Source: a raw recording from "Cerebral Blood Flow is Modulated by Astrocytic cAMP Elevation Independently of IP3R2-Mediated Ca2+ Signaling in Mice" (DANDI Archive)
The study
The authors use AAV to express bPAC, a bacterial enzyme that makes cAMP under blue light, in mouse cortical astrocytes. They ask whether raising astrocyte cAMP changes vessel diameter and whether this needs calcium release through IP3R2. Astrocyte cAMP, astrocyte calcium or labelled plasma was imaged; IP3R2 knockouts, control mice, startle and whisker stimulation are comparisons.

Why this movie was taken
It is one of several calcium recordings with 200 ms or 1 s light pulses, not chosen for what it shows. A male C57BL/6j mouse, about 10 weeks old, under ketamine-xylazine, is filmed from above somatosensory cortex with a one-photon macroscope (560 nm excitation). Left: red astrocyte calcium indicator, brighter as calcium rises; vessels are dark. Right: smoothed change from the first 14 s, mid-grey none, white brighter, black dimmer, range -50 to +50%. Blue light is on at 14.2 to 14.4 s; an even flash then is light leak. Raw 5 Hz frames are averaged in threes (0.6 s per frame, 0 to 89.4 s), an excerpt of a longer recording. Single cells are not resolved; scale is not recorded. Blood volume, movement and bleaching also alter brightness; motion and bleaching are uncorrected.

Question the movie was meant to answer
Does the astrocyte calcium signal change after a brief blue-light pulse, and if so when, where and in which direction?

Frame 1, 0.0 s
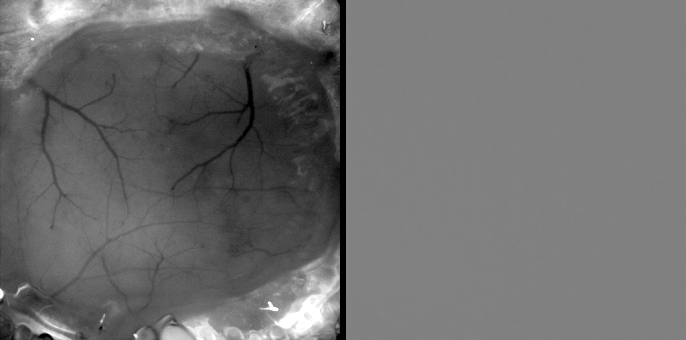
Astrocytes tile this somatosensory cortex, their fine processes among synapses and their endfeet wrapped around blood vessels, so they can link neuromodulatory signals to blood flow and metabolism. Their calcium usually rises when Gq-coupled receptors, such as those for noradrenaline, generate IP3, which opens IP3R2 channels on the endoplasmic reticulum; pumps then clear it. cAMP is a separate messenger, acting through PKA and Epac, and whether it feeds into calcium release is the point being probed. bPAC lets a brief blue pulse make cAMP inside astrocytes without a receptor, and because the enzyme stays active for seconds after light, a response could outlast the 200 ms pulse.

The tissue is now at its pre-light baseline. The indicator gives a diffuse glow pooled from many astrocytes, stronger in the cortex beneath the left vessel tree than on the opposite side, probably reflecting uneven expression or optics rather than higher calcium. Pial vessels stand out because blood lacks indicator and haemoglobin absorbs light; the darker trees are probably veins and the paler crossing vessels arteries. The change map is uniformly neutral, so no region departs from baseline. Ketamine-xylazine is known to suppress spontaneous astrocyte calcium activity, which fits this quiet start, though one frame cannot establish it.

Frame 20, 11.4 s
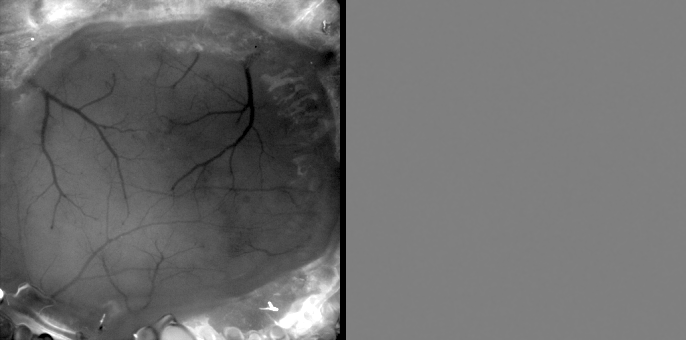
Astrocyte calcium stays at rest, as a population, for more than 11 s before the light: no wave, patch or transient appears over cortex or vessels. The whole field does sink slowly, by roughly one percentage point, mostly in the first 8 s. These seconds help define the map's baseline, so its average must sit near zero and only such changes within it can show. The sink is small and shared by the surrounding bone, so early bleaching or lamp drift is as likely as falling calcium. This supports the earlier suggestion of a quiet start. Ketamine-xylazine probably contributes, since xylazine reduces noradrenaline release and so the Gq drive to IP3R2, though this movie has no awake comparison. Small calcium events in single processes or endfeet could continue unseen in the pooled glow.

The pial vessels keep their calibre and position, so there is no sign of a large blood-volume change or movement. The 560 nm imaging light, which bPAC absorbs poorly, causes no evident calcium rise, leaving a nearly stable reference for the blue pulse.

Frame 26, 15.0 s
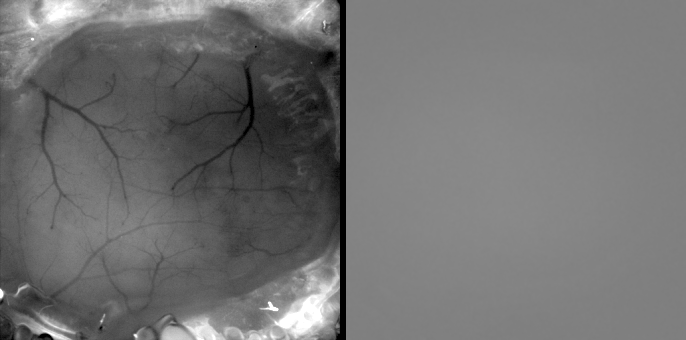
The blue pulse has now been delivered, so astrocyte bPAC should have begun converting ATP to cAMP, although nothing here reports cAMP directly. The first brightening, at 14.4 s, is mostly light leak: it lifts the whole field almost evenly, by about 3 to 5%, including the bone around the window.

By 15.0 s the bone is back at baseline, yet a gain of about 3% remains in central and left-central cortex, halving on the opposite side and vanishing at the margins. This tissue-centred pattern could be the start of an astrocyte calcium rise, with cAMP acting through PKA or Epac to promote release from stores. It is equally early enough to be blue-light photoswitching, which in jRGECO1a and related red indicators raises fluorescence without calcium (PMC13167472); which indicator is used here is not stated. Persistence, growth or spread over the next seconds would favour calcium; prompt decay would favour the artefact.

The pial vessels show no clear change in calibre, so large-vessel dilation or constriction does not explain the gain.

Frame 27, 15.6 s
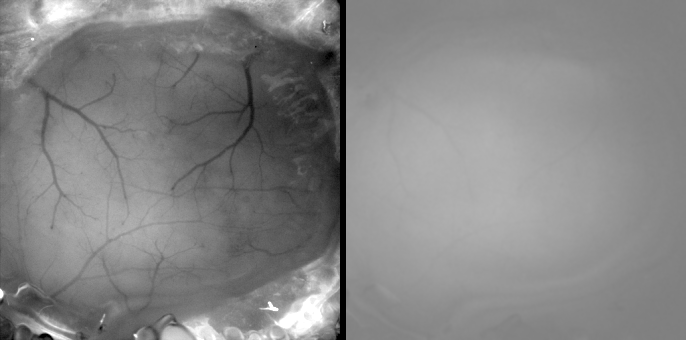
Astrocyte calcium is now climbing steeply across the exposed cortex, more than a second after the blue light went off. The gain grows from a few percent at 15.0 s to very roughly 15 to 20% in central cortex. Growth in darkness argues against both light leak and simple photoswitching, which should fade once the pulse ends, so the faint gain at 15.0 s was probably at least partly the foot of this rise.

The larger veins gain less than the tissue around them and show faintly in the change map, as expected if the signal comes from indicator-filled astrocytes. They keep their calibre, so large-vessel constriction is an unlikely cause.

The rise is broad, with no visible front, suggesting that astrocytes respond in parallel rather than by a wave crossing cortex; its weaker edges may reflect light or expression. The delay fits accumulating cAMP, perhaps through Epac-driven IP3 production or PKA-sensitised IP3R2, but the movie cannot identify the route.

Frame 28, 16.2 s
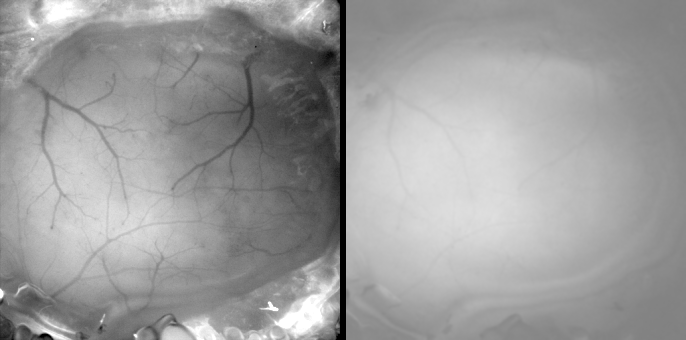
Astrocyte calcium is still rising fast: in 0.6 s the gain roughly doubles, to about 31% above baseline in central cortex and 35% in left-central cortex, nearly two seconds after the light went off. The steps since 15.0 s are at least as steep as those before, so the peak has not been reached. Such a climb in darkness makes photoswitching an unlikely main cause. It suggests self-amplifying store release, in which calcium helps open more IP3 receptors, probably while bPAC is still making cAMP. In other cells PKA potentiates release through IP3R2, but cAMP alone does not open the channel (PMC5471599), so some resting or newly made IP3 would also be needed; this movie cannot show whether IP3R2 is involved.

The response keeps its broad shape, strongest in central and left-central cortex. Weaker tissue is not only dimmer but slightly late: the opposite side and the margins are gaining on the centre. No sharp front is visible, so a lower cAMP dose that takes longer to reach the release threshold would fit, as would fast local spread blurred by the optics. The veins lag the tissue and the pial vessels keep their calibre, so a blood-volume change is unlikely to explain so large a gain.

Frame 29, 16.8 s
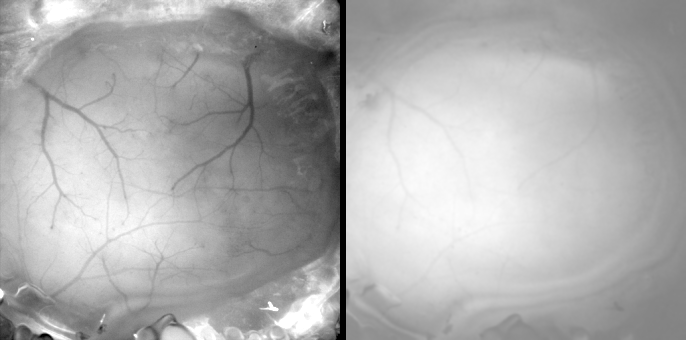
Astrocyte calcium keeps rising about 2.5 s after the pulse, but the climb is beginning to slow. Central cortex gains another 8 percentage points, to about 39% above baseline, and left-central cortex 11 to 12, to about 47%, compared with roughly 14 and 17 points in the previous step. The brightest tissue is close to the map's +50% limit, so further growth there may soon be hidden. Slowing would fit calcium-dependent closing of IP3 receptors, partial store depletion and faster pumping by SERCA, though indicator saturation could also flatten the signal.

The response still strengthens over the same broad territory, including the opposite side at lower amplitude, where the rise slows less than at the centre, so that weaker tissue continues to lag. There is no sharp travelling front. Veins and the paler crossing artery now stand out more clearly as lower-gain lines, mainly because the surrounding astrocyte signal has grown; their calibre does not change, so a vascular response cannot be claimed.

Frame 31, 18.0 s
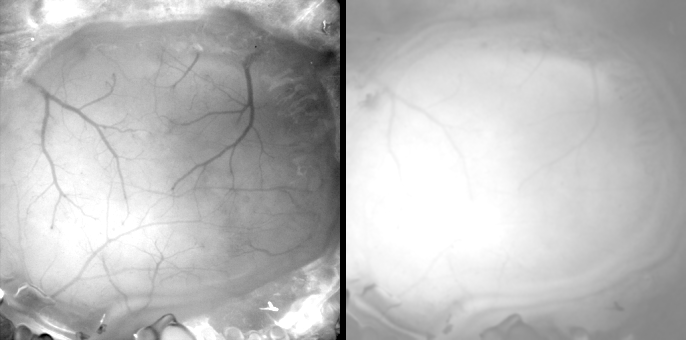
Astrocyte calcium is at or near its peak across the cortex 3.6 s after the pulse, but not everywhere at once. Central tissue has already levelled off at about 42% above baseline, its peak falling between 17.4 and 18.0 s. Left-central cortex passes the map's +50% limit by 17.4 s and barely grows after that, to at least 52% in the fluorescence itself, while lower-left cortex and the opposite side, at about 27%, are still edging up. The zone above the limit widens mainly toward the lower-left tissue. That edge is a threshold being crossed in tissue already close to it, not evidence of a calcium wave. Fine vein branches vanish there because their own signal, mostly scattered from surrounding astrocytes, is clipped too.

The slowing supports the earlier reading that release is coming into balance with SERCA and plasma-membrane pumping, although indicator saturation remains possible. The later peak in weaker tissue and in lower-left cortex probably reflects differences in bPAC expression or blue-light dose, which cannot be separated here. Large pial vessels keep their calibre, so the response still reads as astrocytic.

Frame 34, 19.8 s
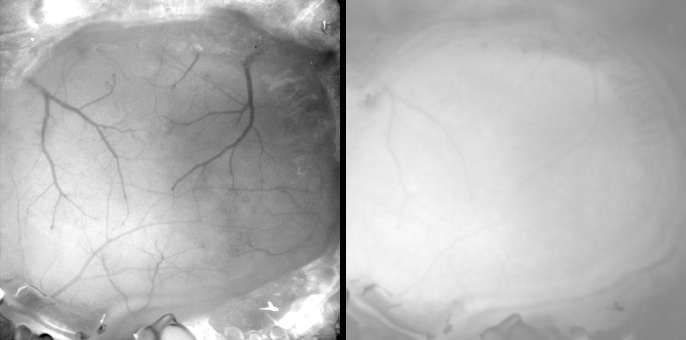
Astrocyte calcium has passed its peak and is now falling in the strongly responding cortex, roughly four to five seconds after the pulse. The turn is staggered: central tissue turns between 17.4 and 18.0 s, left-central cortex at about 18 s, lower-left cortex and the opposite side at about 18.6 s, and the far margins nearer 19 s. By 19.8 s central cortex has dropped from about 42% to 33% above baseline and left-central and lower-left cortex to 43 to 45%, while the opposite side has lost only 2 to 3 points. A prompt turnover makes indicator saturation less likely as the main reason the rise slowed.

Uptake by SERCA and export across the plasma membrane now probably outpace release, as IP3 receptors close or stores run down. bPAC activity is known to outlast light by seconds, so cAMP may still be high; if so, calcium does not simply track it.

Tissue that rose later also turns later, as if each region runs its own release and clearance on a slightly different clock; no sharp front crosses the field. Veins reappear mainly as clipping ends. Pial vessels keep their calibre, although rising blood volume in unresolved vessels could add some dimming.

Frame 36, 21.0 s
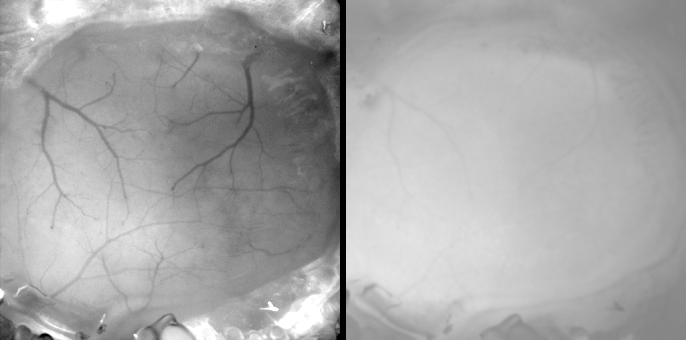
Astrocytes are now clearing calcium across the whole exposed cortex. In 1.2 s the gain falls by 7 to 9 percentage points in the stronger regions, to about 26% above baseline in central cortex, 34% in left-central and 37% in lower-left cortex. The fall is steady over both 0.6 s steps but slower than the steepest climb, which added 14 to 18 points in 0.6 s. That asymmetry fits fast, self-amplifying release from stores followed by slower SERCA and plasma-membrane pumping, though slow unbinding of calcium from the indicator may stretch the decline.

Lower-left astrocytes, which peaked later than their left-central neighbours, now hold the highest level, and the opposite side, also late to peak, has lost a smaller fraction of its gain than central tissue. No retreating front is visible. This supports local clearance within many astrocytes, started at slightly different times, rather than a wave leaving the field. The veins fade in the change map as the surrounding signal falls, and the pial vessels keep their calibre. Increased blood volume in unresolved vessels could still contribute to the dimming.

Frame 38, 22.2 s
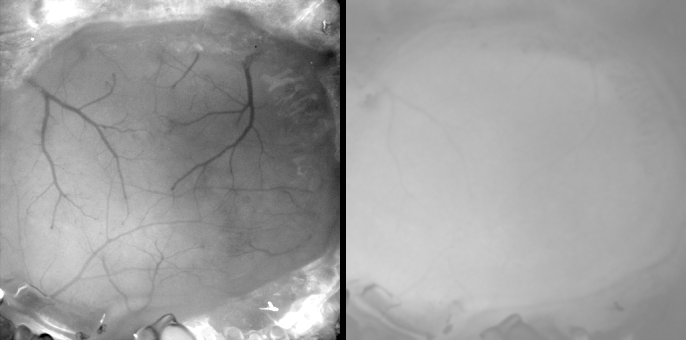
Astrocytes are still lowering their calcium across the whole exposed cortex, with no plateau or second rise so far. The gain drops to very roughly 20% above baseline in central cortex and 26 to 28% in left-central and lower-left cortex, so central tissue has lost about half its peak some four seconds after the turn. Each 1.2 s now removes somewhat fewer percentage points, but a similar fraction of what remains. That is what clearance by SERCA and plasma-membrane pumps would produce once release has largely stopped, because flux falls as calcium falls. Indicator unbinding could shape the same curve.

The more responsive astrocyte territory remains highest but loses the most in absolute terms, so regional differences are shrinking without a retreating front. Veins fade with the surrounding signal, and pial vessels show no clear calibre change. If bPAC has kept cAMP high, it is not sustaining the calcium peak, but cAMP itself is unmeasured here.

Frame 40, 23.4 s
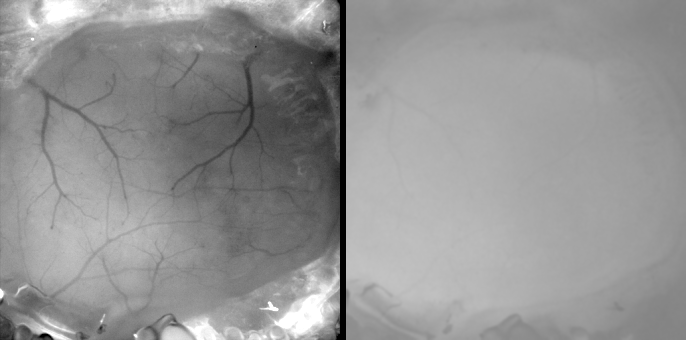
Astrocytes are still clearing calcium 9 s after the pulse, with no renewed release visible. The gain slips through both 0.6 s steps to about 15 to 17% above baseline in central cortex and just over 20% in left-central and lower-left cortex. Each 1.2 s still removes roughly a fifth of what remains, which suggests a decay time constant of very roughly 5 s. This continues to fit pumping by SERCA and the plasma membrane against little remaining release, though the indicator's own kinetics may contribute.

Neighbouring and opposite tissue falls in parallel, so astrocytes appear to recover locally. If clearance alone governs the tail, calcium should settle back to baseline; a lasting plateau would suggest continued release, whereas an undershoot could mean lower calcium, but also more blood or bleaching. The vein traces fade with the tissue gain, and pial vessels show no clear calibre change.

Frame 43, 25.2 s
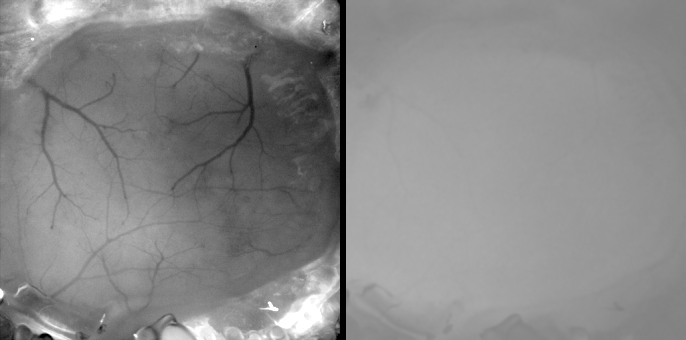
Astrocyte calcium continues to settle toward baseline almost 11 s after the pulse, with no second release visible. The gain falls through each 0.6 s step to about 12% in central cortex and 15 to 16% in left-central and lower-left cortex. This still roughly fits the 5 s decay suggested earlier, so a plateau is not yet evident. SERCA and plasma-membrane pumps are probably clearing the remaining calcium, with flux shrinking as calcium falls.

The regional gap is now only a few percentage points, as expected if strongly and weakly responding astrocytes lose similar fractions of their gain. In cultured neurons, currents that report cAMP peak about 1 s after a brief bPAC flash and take about 10 s to halve (PMC8522238), so astrocyte cAMP may still be raised; if so, calcium release has become less sensitive to it or its stores are partly empty, but neither is measured here.

The veins have nearly merged with the tissue in the change map, and pial vessels keep their visible calibre.

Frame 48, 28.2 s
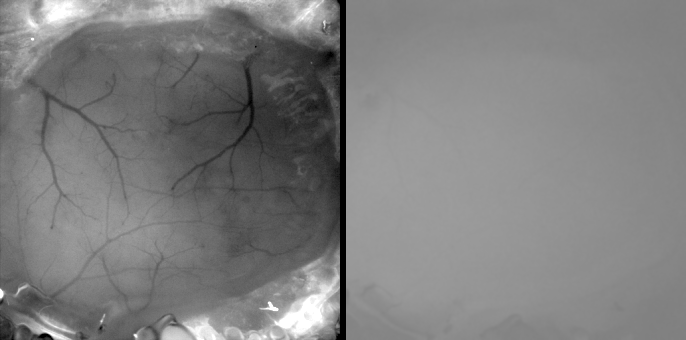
Astrocyte calcium is approaching baseline 14 s after the pulse, but in the strongly responding cortex its decline has slowed. The gain is still about 9% above baseline in central cortex and 10 to 11% in left-central and lower-left cortex, some 65 to 70% of the 25.2 s level, where a 5 s decay would have left 55%. The opposite side, at about 5%, and the margins, at about 3%, keep close to that earlier pace. A slower tail is therefore appearing where the response was largest, although no second release is visible.

SERCA and plasma-membrane pumps are probably still removing calcium, but against a small continuing release, perhaps from astrocytes that hold more cAMP. A slight fall in blood volume in unresolved vessels would also brighten the tissue and mimic such a tail. The pial vessels keep their calibre, which argues against a large vascular change, and their traces have almost gone from the change map.

With so little gain left, bleaching or a small blood-volume change can shift the reading noticeably, so a later dip below baseline would not by itself prove lower calcium.

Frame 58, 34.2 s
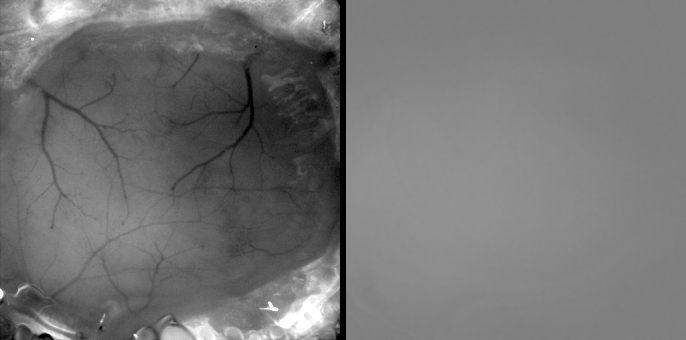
Astrocyte calcium is close to recovered 20 s after the pulse, but the responsive cortex now clearly follows a slow tail rather than the early decay. The gain is still 5 to 7% above baseline in central, left-central and lower-left cortex, where a 5 s decay from 28.2 s would have left 3% or less. It is falling by only about half a percentage point per second, with a time constant of roughly 11 to 13 s. The opposite side has continued at the faster pace to about 2%, and the margins are back at neutral.

A small residual release, perhaps from astrocytes still holding some cAMP, could sustain this tail. Slow indicator kinetics alone fit less well, because the same indicator recovers faster on the opposite side. Less blood in unresolved vessels could also brighten the responsive cortex without calcium; this recording cannot separate it from release.

What remains is a faint, smooth excess in the regions that responded most. Pial vessels keep their calibre and have left no clear trace in the change map, so no large-vessel response accompanies recovery. So far the pulse has produced one transient with a slow shoulder, not repeated oscillations of the pooled signal.

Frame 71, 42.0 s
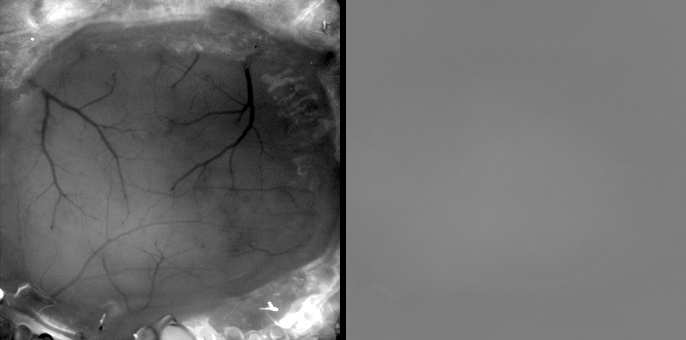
The astrocyte calcium signal moves down its slow tail and is now almost back to its pre-light level, nearly 28 s after the pulse. The gain falls without a second rise, from 5 to 7% to about 2% above baseline in central, left-central and lower-left cortex. The fall is nearly steady, at about 0.4 to 0.6 percentage points per second, instead of flattening as a pump-driven return to rest should. A further slow process, such as the end of residual release, a change in blood volume or bleaching, therefore probably adds to it.

Upper cortex, which peaked as high as central tissue, is already at or just below neutral, the opposite side is at neutral, and the margins are one to two percent below. The faint excess is now centred near the middle of the exposed cortex, so the size of the first response does not by itself decide which astrocytes finish last. Faster clearance in upper cortex is one possibility; a local rise in blood volume or uneven bleaching could look the same.

Pial vessels keep their calibre. The pooled signal still shows one transient, with no undershoot in the central tissue yet.

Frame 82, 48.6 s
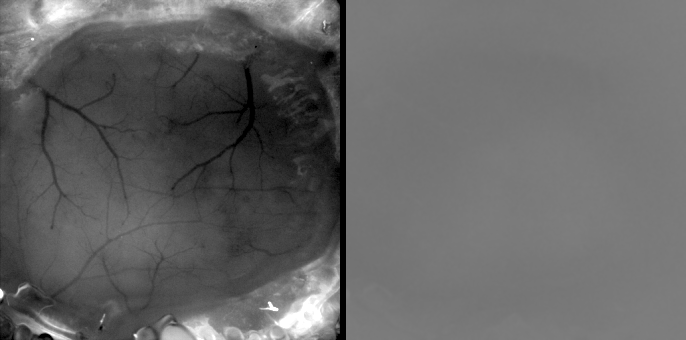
The astrocyte calcium signal does not level off at baseline but slips below it, 34 s after the pulse. Central cortex falls through the interval from about 2% above baseline to about 2% below, while left-central and upper cortex reach roughly 3 to 4% below. The slow tail seen at 34.2 s was therefore not a lasting plateau.

Calcium may really be undershooting rest, for example if pumps stay active while stores are partly empty and resting release is low. Alternatively, more blood in unresolved vessels could absorb light and dim the indicator, with calcium unchanged. Bleaching may contribute: the signal already sank by about one percentage point in the 14 s before the pulse, and that pace continued would give a loss of similar size by now. It cannot explain the timing alone, because central cortex is falling at about 0.65 percentage points per second, several times faster than before the light and faster than between 34 and 42 s. The bone at the upper edge is also about 3% down, although it glows partly with light scattered from cortex, so a field-wide drift is not excluded yet. Large pial vessels keep their calibre, so dilation there is not evident. The dip is small, and its persistence will matter.

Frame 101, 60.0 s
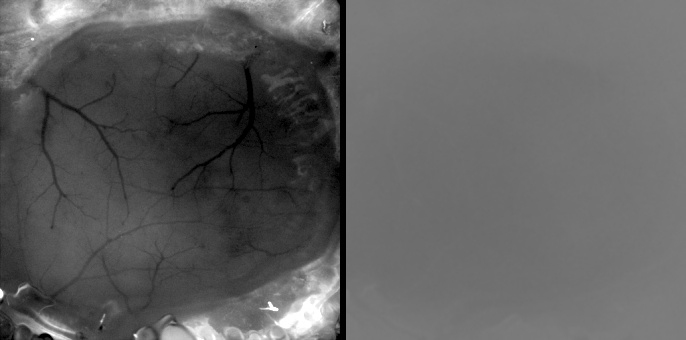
The astrocyte calcium signal sinks further below its pre-light level instead of recovering, so the late dip persists 46 s after the pulse. Central and left-central cortex falls to very roughly 5 to 7% below baseline. Most of that loss comes by about 56 s, and the level then changes little. The central tissue, last to lose its excess, has now joined the dip, while the outer margins and bone fall less.

This broad, cortex-centred pattern makes lamp drift alone unlikely. Astrocytes may be holding less calcium than at rest, perhaps because stores remain partly depleted or lasting PKA activity favours calcium removal. Alternatively, more blood in small unresolved vessels could absorb both the 560 nm light and the indicator's emission; in that case calcium need not have fallen. The large pial vessels keep their visible calibre, which does not exclude this. Bleaching could add to the loss, but the apparent slowing after 56 s fits poorly with steady bleaching as the sole cause.

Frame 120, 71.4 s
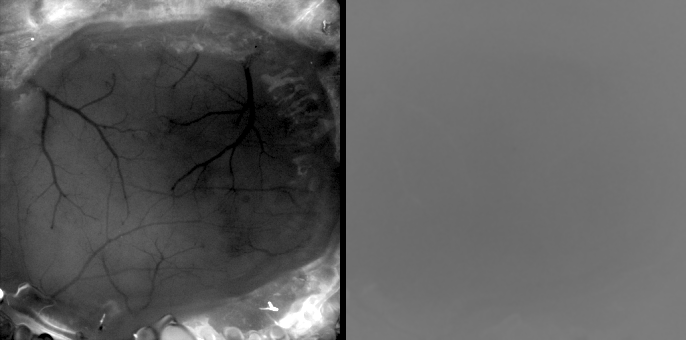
The astrocyte calcium signal shows no recovery: 57 s after the pulse, central and left-central cortex is about 7 to 8% below its pre-light level and the opposite side 5 to 6%. A last slow fall of up to about one percentage point ends by roughly 66 s, after which the level holds. The dip remains broad and cortex-centred, shallower toward the margins, with no second transient.

This levelling weakens steady bleaching as the main cause, unless slow recovery is masking it. Bleaching at the slow pace seen before the light could still account for part of the loss. bPAC has probably switched off by now, and phosphodiesterases should be breaking down its cAMP, so a lasting fall in calcium would need a slower downstream effect, such as PKA phosphorylation or incomplete store refilling. A sustained rise in blood volume in unresolved vessels would fit equally well. The large pial vessels keep their calibre, which does not separate these explanations; a plasma-labelled recording, or an indicator insensitive to calcium, could.

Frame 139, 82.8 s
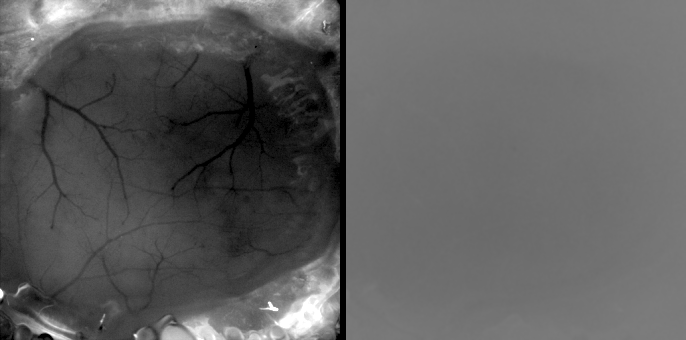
The astrocyte calcium signal holds its late, lowered level, with no second transient and no clear recovery 68 s after the pulse. Central and left-central cortex stays about 7 to 8% below the pre-light reference, less toward the margins, and any change over this interval is under half a percentage point.

The level has now been nearly flat for about 17 s, which further weakens steady bleaching as the sole cause. It also outlasts the expected activity of bPAC, so continuing cAMP synthesis probably does not sustain it. Incomplete store refilling or lasting PKA phosphorylation could still hold calcium low. However, if resting calcium was already low under ketamine-xylazine, there may be little room for a further fall, which makes more blood in unresolved vessels, or slow drift in the anaesthetised brain, at least as plausible. Large pial vessels keep their calibre, so the cause remains open. The large early calcium rise is the secure response; the dip is not securely calcium.

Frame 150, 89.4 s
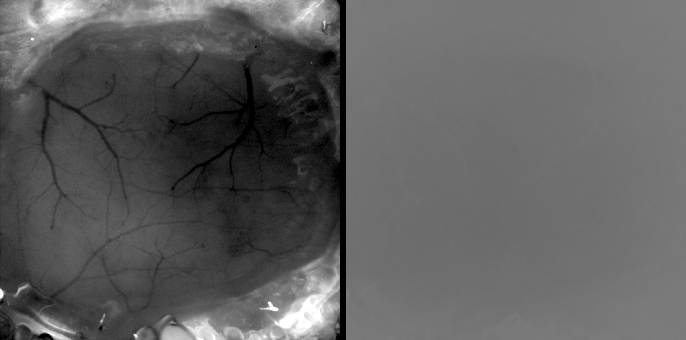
The astrocyte calcium signal stays slightly lowered to the end of the excerpt, 75 s after the pulse, with no second transient and no return to baseline. Central and left-central cortex remains about 7% below the pre-light level. Any further loss is no larger than the flicker, and large pial vessels keep their calibre, so the cause of the dip stays open.

Overall, astrocytes answered one 200 ms pulse with a single broad calcium rise. It was evident by about a second after light-off, peaked at 3 to 4 s above 50% in left-central cortex and up to a second or so later in weaker tissue, and then decayed with a time constant of about 5 s. From about 26 s the strongly responding cortex fell more slowly, before the signal slid below baseline at about 45 s. This fits brief store release followed by pumping, perhaps with a small residual release. The absence of a second transient may reflect falling cAMP, refractory IP3 receptors or anaesthesia.

I called the rise secure, but its dependence on cAMP is not: that needs mice without bPAC, and a role for IP3R2 needs the knockouts.

